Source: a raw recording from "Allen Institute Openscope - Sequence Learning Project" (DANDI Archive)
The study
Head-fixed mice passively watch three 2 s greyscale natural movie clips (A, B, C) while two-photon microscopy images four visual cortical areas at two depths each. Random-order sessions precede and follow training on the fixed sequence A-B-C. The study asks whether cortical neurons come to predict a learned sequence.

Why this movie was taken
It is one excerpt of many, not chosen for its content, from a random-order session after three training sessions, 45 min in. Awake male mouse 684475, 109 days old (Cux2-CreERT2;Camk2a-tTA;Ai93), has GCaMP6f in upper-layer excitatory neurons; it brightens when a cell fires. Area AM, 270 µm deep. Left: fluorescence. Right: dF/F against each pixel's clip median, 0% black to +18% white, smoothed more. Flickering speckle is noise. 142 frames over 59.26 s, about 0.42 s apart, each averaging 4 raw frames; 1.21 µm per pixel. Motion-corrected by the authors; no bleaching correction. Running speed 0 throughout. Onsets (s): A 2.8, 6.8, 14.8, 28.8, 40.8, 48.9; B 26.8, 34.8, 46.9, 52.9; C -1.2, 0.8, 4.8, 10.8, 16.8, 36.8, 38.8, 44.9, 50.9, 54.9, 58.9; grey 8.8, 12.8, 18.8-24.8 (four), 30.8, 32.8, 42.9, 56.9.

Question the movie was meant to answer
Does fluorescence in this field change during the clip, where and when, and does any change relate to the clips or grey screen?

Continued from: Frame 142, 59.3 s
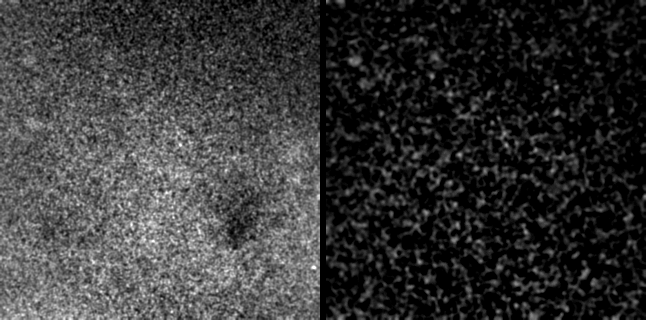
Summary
Layer 2/3 excitatory neurons in AM integrate visual input with recurrent activity. When they spike, calcium enters and GCaMP6f brightens; clearance then dims it, here usually within about a second. Over the movie the population fired sparsely, but three neurons differed clearly. One across the presumed vessel fired 0.9-1.4 s into all four showings of B (27.7, 35.7, 47.9 and 53.8 s; the third weakly) and at no other time. A second, about 50 µm from it, burst mostly in grey or from grey onward (10.5, 13.9, 20.6, 24.8, 26.5 and 31.9-33.2 s), but also in A (3.4 s) and C (12.2 s). A third, at the vessel's lower end, fired in C (5.5, 17.7 and 40.3 s), in A (15.6 s) and in grey (19.3-20.6 s). The neuropil brightened and dimmed across the field, most consistently 0.4-1.0 s into C, with other lifts in B and grey.

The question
Yes: fluorescence changes during the clip, and two of the changes relate to the clips. The B-responsive neuron answered four of four B showings at the same phase and none of the 25 other complete clip or grey periods; no other place in the field behaved this way, and shuffling the clip labels did not reproduce it. The neuropil rose after all nine complete C onsets, by about 1% on average, against 0.3-0.4% for A, B and grey. The other two neurons had no reliable link: the lower one burst in three of nine C showings, at different phases, and the other needed no image. Neuropil also rose in grey (24.4 s), so part of it is internally driven. In this mouse's AM, neuropil rose after C and B but not A the day before, and already did so before training, though the mouse was then running. The neuropil response is therefore probably sensory rather than learned. One minute of random order cannot test learned prediction.

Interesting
1. One neuron may be tuned to a single passage of B, with stable timing but varying strength. I am confident of the timing and unsure what in the scene drives it. In this mouse line, imaging of this kind misses most one- and two-spike events (PMC8060029), so its silence elsewhere may hide single spikes. All B showings in the session, and the clip cut into segments, would show its selectivity.

2. The neuropil follows C more dependably than the somata do. In V1, too, neuropil responses to moving gratings are more reliable than those of nearby cells (PMC5519560). Confidence that it is neural is fairly high: the lift scales with the tissue's brightness, unlike a light leak, and does not follow the vessel's outline, unlike movement. Imaging labelled axons entering AM would show whether it is incoming drive.

3. At 29.0 s a patch, two edge structures and a thread brighten together, then the patch fades over about a second. Joint firing of several cells and their dendrites is my preferred reading, because fixed landmarks did not change, but confidence is moderate. A static red marker and fast volume imaging would exclude a focal shift.

